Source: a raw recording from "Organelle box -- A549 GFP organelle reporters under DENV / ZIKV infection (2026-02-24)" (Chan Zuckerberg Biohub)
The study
Live human A549 lung adenocarcinoma cells, each well carrying one GFP-tagged organelle marker, were imaged in 3D every 6 h on a spinning-disk confocal, either uninfected (two wells) or infected with dengue or Zika virus. The collection allows organelles to be compared across these conditions.

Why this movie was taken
It is one of 9 dengue fields for this marker, all from well C5; fields may overlap and are not independent replicates. Left: GFP-tagged RAB11A, a marker for recycling endosomes, as a maximum projection that may not span the cells' whole depth, shown with gamma 0.7 and fixed contrast; the brightest parts can saturate. Right: label-free phase of the same field, one plane, reconstructed from brightfield. There are only 4 frames, at 0, 6, 12 and 18 h after the first; filming began a few hours after virus was added, exact delay and dose not given. 0.352 µm per pixel. No channel reports which cells are infected. Cells can move, divide or detach unseen between frames, and bleaching, drift and focus are uncorrected.

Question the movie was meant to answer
Do the distribution and brightness of the RAB11A signal, or the cells' shape and number, change over 18 h in a dengue-infected well, and does any change differ from uninfected wells?

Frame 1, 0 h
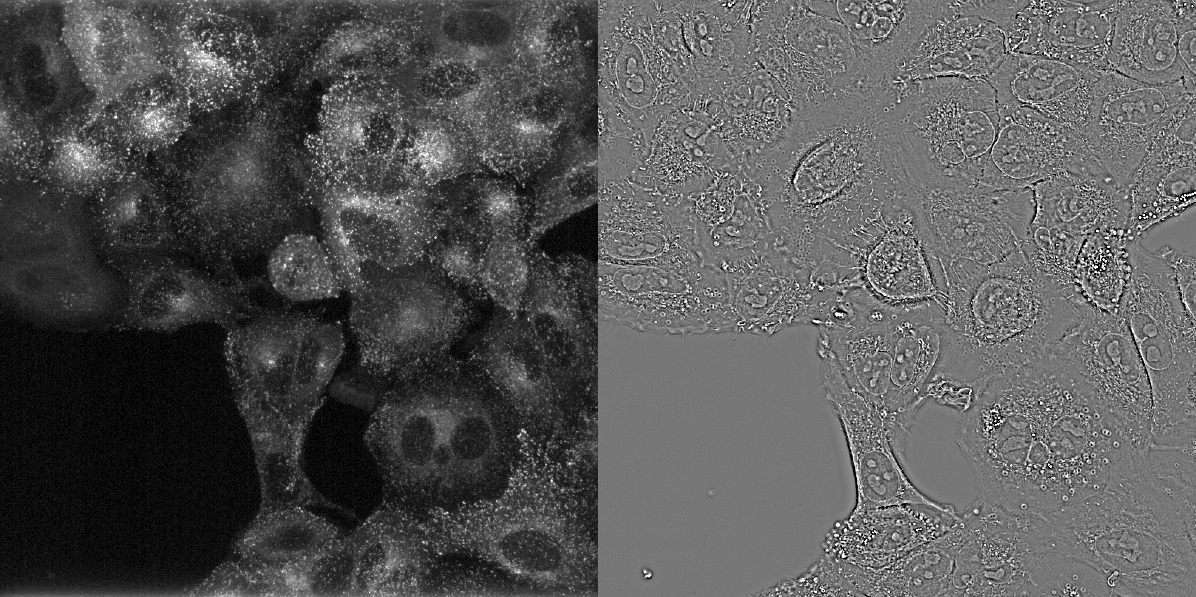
These A549 cells are recycling membrane through RAB11A endosomes. GTP-bound RAB11A sits on vesicles that return internalised receptors to the surface. In other cells these vesicles shuttle on microtubules between a compartment near the centrosome and the periphery, while inactive RAB11A is held in the cytosol. Both arrangements appear here: many cells gather marker into a bright cluster beside the nucleus and scatter fine puncta out to their edges, above a diffuse haze that is weaker over most nuclei.

Dengue virus enters by endocytosis and replicates on ER-derived membranes. Loss of RAB11A holds the core protein of a related virus, hepatitis C, at the Golgi before release [PMC10747773], so the experiment asks whether dengue infection redistributes this pathway.

A few hours after virus addition, the cells form a mostly flat, spread sheet bordering a cell-free gap, without widespread rounding or loss. Marker level and clustering already vary greatly from cell to cell; with no infection reporter, that could simply reflect expression or cell cycle. Two abutting cells at the gap each hold a compact focus and are perhaps recent daughters. A large cell with two nuclei concentrates marker between them. Two cells are already compact: one has fine projections resembling retraction fibres, the other a granular body with a beaded edge. Both hold puncta without a clear juxtanuclear cluster, so they may be contracting, entering or leaving division, or stressed.

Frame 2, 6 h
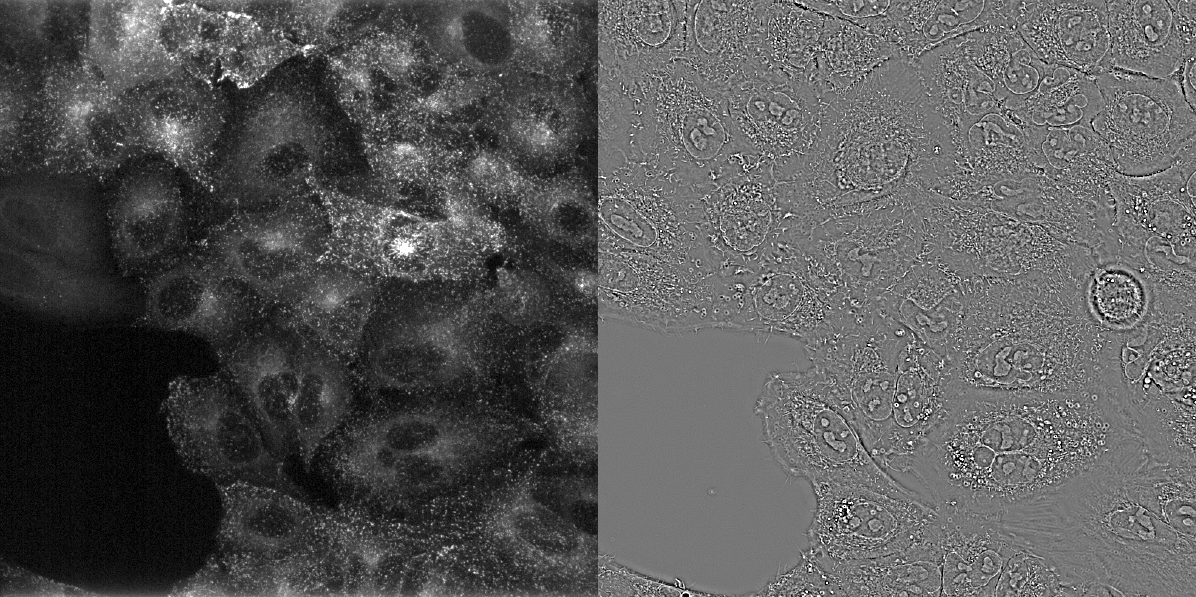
The sheet is still motile and adhesive: cells at its margin have spread into the cell-free gap, one with a broad, thin front, shrinking it by about a fifth, and the small opening among them has nearly closed. In migrating cells generally, Rac-driven actin protrusion powers such spreading, while recycling supplies membrane and adhesion receptors; in A549 cells, losing the RAB11 effector RCP lowers N-cadherin and slows migration [PMC5739595]. This movie does not test that link.

RAB11A changes unevenly. One elongated cell now holds an intense juxtanuclear cluster with puncta radiating from it, as expected if vesicles gather at the centrosome along microtubules. Another bright cell lines its edge with marker. Many neighbours keep a modest cluster and scattered puncta, so there is no field-wide redistribution. Infection, expression level, cell cycle or cells changing places could all explain these two.

The compact cell with fine projections is no longer recognisable; flat cells occupy its place, so it probably respread, divided or moved. A fully rounded cell now sits about 12 µm from where the granular compact cell was, so it may be that cell, further contracted, or a newly rounded neighbour in mitosis or detaching; no chromosome marker separates these. The large binucleate cell persists, still packed with granules.

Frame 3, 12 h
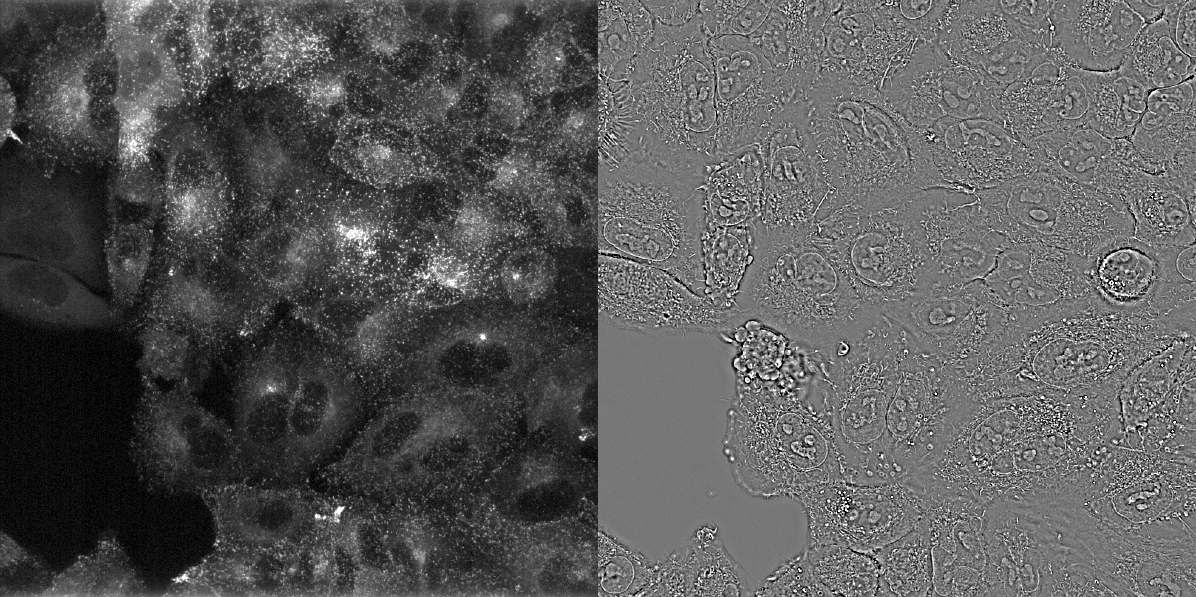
Recycling endosomes remain juxtanuclear in many cells, without a shared collapse or dispersal, while the sheet turns over around them. The intense, star-like RAB11A cluster is gone; near its place two neighbouring cells carry looser bright patches with abundant puncta. They could be daughters that inherited a strongly expressing cell's marker, or the cell may have remodelled and moved; six-hour gaps hide which. Small, intense clumps also mark a few cell borders, one where fibres suggest a retracting edge.

The margin has advanced further and cells now enter the gap from its opposite side too, so adhesion and motility persist. Yet one cell there is now a cluster of blebs with only diffuse, modest RAB11A signal, an appearance consistent with apoptosis. Dengue can kill cells, but uninfected cultures also lose cells, so one death cannot be attributed to virus.

A rounded cell remains about 10 µm from the earlier one's position. It holds one compact RAB11A focus and nucleolus-like bodies, which suggests an interphase cell rather than one in mitosis. If it is the same cell, it has probably left mitosis without respreading, or was loosening its adhesion all along. The large binucleate cell persists, its granules now gathered beside the nuclei.

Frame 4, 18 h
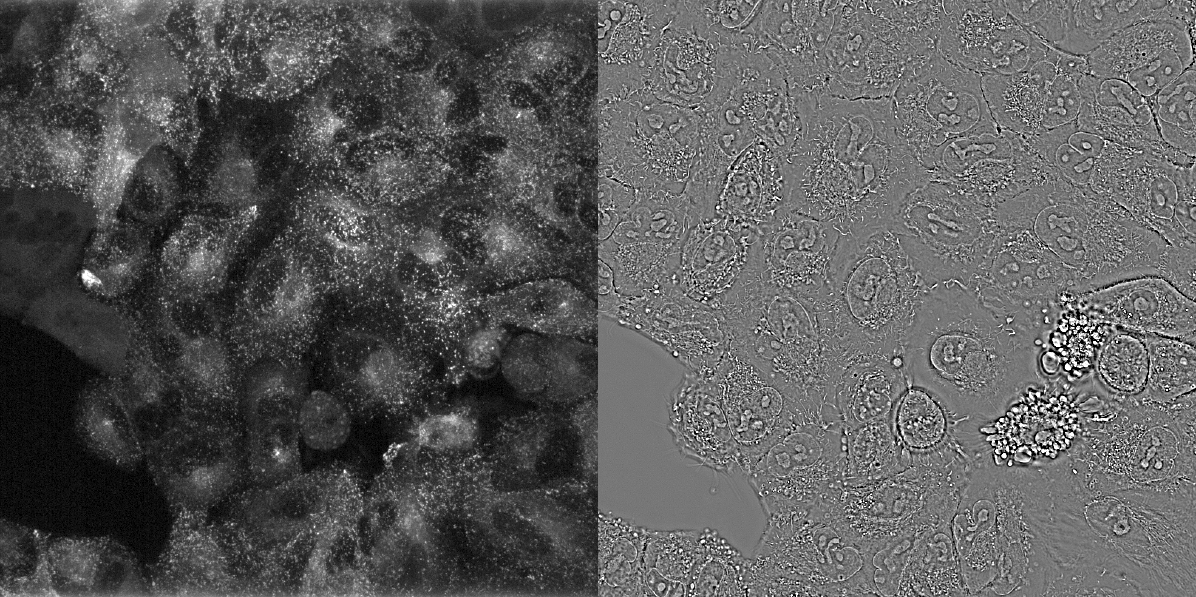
The sheet keeps spreading while losing individual cells: its margin has moved further into the gap, flat cells now occupy the site of the earlier blebbed cell, and two new cells have broken into clusters of blebs, consistent with apoptosis, with uneven RAB11A signal still in both. One lies where the large binucleate cell was, which is no longer recognisable, so that cell has probably died. The other lies where a flat cell with one very large nucleus was, and about 30 µm from the earlier rounded cell, so the flat cell is the likelier origin. The rounded cell is gone; it may have respread as the thick cell nearby, which holds one RAB11A focus. Another rounded cell, tethered by fine fibres, holds diffuse RAB11A without a cluster, as expected if it is mitotic or detaching, and one more abuts a dying cell.

In most survivors, RAB11A endosomes still gather beside the nucleus with scattered puncta. The two brightest patches have loosened into puncta, one partly ringing a nucleus, while a compact cell carries an intense clump at its edge, perhaps accumulated endosomes or an aggregate.

Dengue need not be the cause: A549 cells fully infected with dengue 2 looked like uninfected ones at 28 h [PMC3966871], and uninfected fields of this dataset also contain blebbed cells. No uniform RAB11A redistribution has appeared over 18 h.

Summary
RAB11A endosomes return internalised receptors and membrane to the surface. In other cells, they shuttle on microtubules between a juxtanuclear compartment and the periphery. At 0 h, these A549 cells already vary: many have a cluster beside the nucleus plus scattered puncta, others are mostly diffuse, and two are compact. By 6 h, the margin has spread into the cell-free gap and nearly closed a small opening; one cell holds an intense star-like cluster, another has marker along its edge, and one is fully rounded. By 12 h, the intense star is gone, with looser bright patches in neighbouring cells nearby; a marginal cell has blebbed, and a rounded cell remains near the earlier one's position. By 18 h, flat cells cover the first blebbing site and the margin has advanced again. Two more cells have blebbed, consistent with apoptosis, one where the large binucleate cell was, and others are rounded. Most survivors still combine juxtanuclear clusters with scattered puncta, so the recycling system keeps its general arrangement while individual cells remodel, move or die.

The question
The movie answers this partly. Individual cells differ strongly in RAB11A, but clusters and puncta persist throughout, with no shared redistribution. Mean signal over the cells rises only about 6% in 18 h and the density of puncta stays within about 7%; saturation, uncorrected bleaching and cell movement could hide a modest change. Shape changes more clearly: the main gap shrinks from about 6,650 to 2,100 µm², compact cells are present from 0 h, and blebbed cells go from none at 0 and 6 h to one at 12 h and two at 18 h. Visible nuclei rise from roughly 40 to roughly 55 by eye, through division, entry or both, so losses do not outpace gains. Four uninfected fields from two wells behave alike: brightness rises 3 to 14%, gaps close, and rounded and blebbed cells also occur. No dengue-specific change is therefore evident. The heavily beaded cells seen here and in one other dengue field look scarcer in those controls, but the numbers are too small to decide, infected cells are unmarked, and all dengue fields come from one well.

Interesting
1. A group of cells beside the gap stays dim and diffuse in every frame, with fewer than 5 puncta per 1,000 µm² against 100 to 120 in the middle of the sheet. They could express little marker or hold it largely cytosolic and inactive. Uninfected fields contain such cells too, so infection is not needed. The pattern is clear; its cause and the cells' identity over time are uncertain. Staining endogenous RAB11A and its effector RAB11-FIP1, with dengue NS3, would separate low expression from altered recruitment or infection.

2. A granular compact cell at 0 h and rounded cells at 6 and 12 h each lie within about 12 µm of the one before. One cell may have stayed contracted for 12 h, or different cells may have rounded in turn. The compact RAB11A focus and nucleolus-like bodies at 12 h argue against mitotic arrest at that time. Confidence is low; imaging every 10 minutes with chromosome and caspase reporters would decide.

3. Intense RAB11A clumps sit at a few cell edges at 12 h, and a large one is on a compact cell at 18 h. They could be endosomes gathered at retracting or contact edges, or aggregated marker. Similar bright tips occur in uninfected fields, so they are unlikely to be specific to dengue. Their nature is unknown; transferrin chase and photobleaching recovery would test cargo access and exchange.

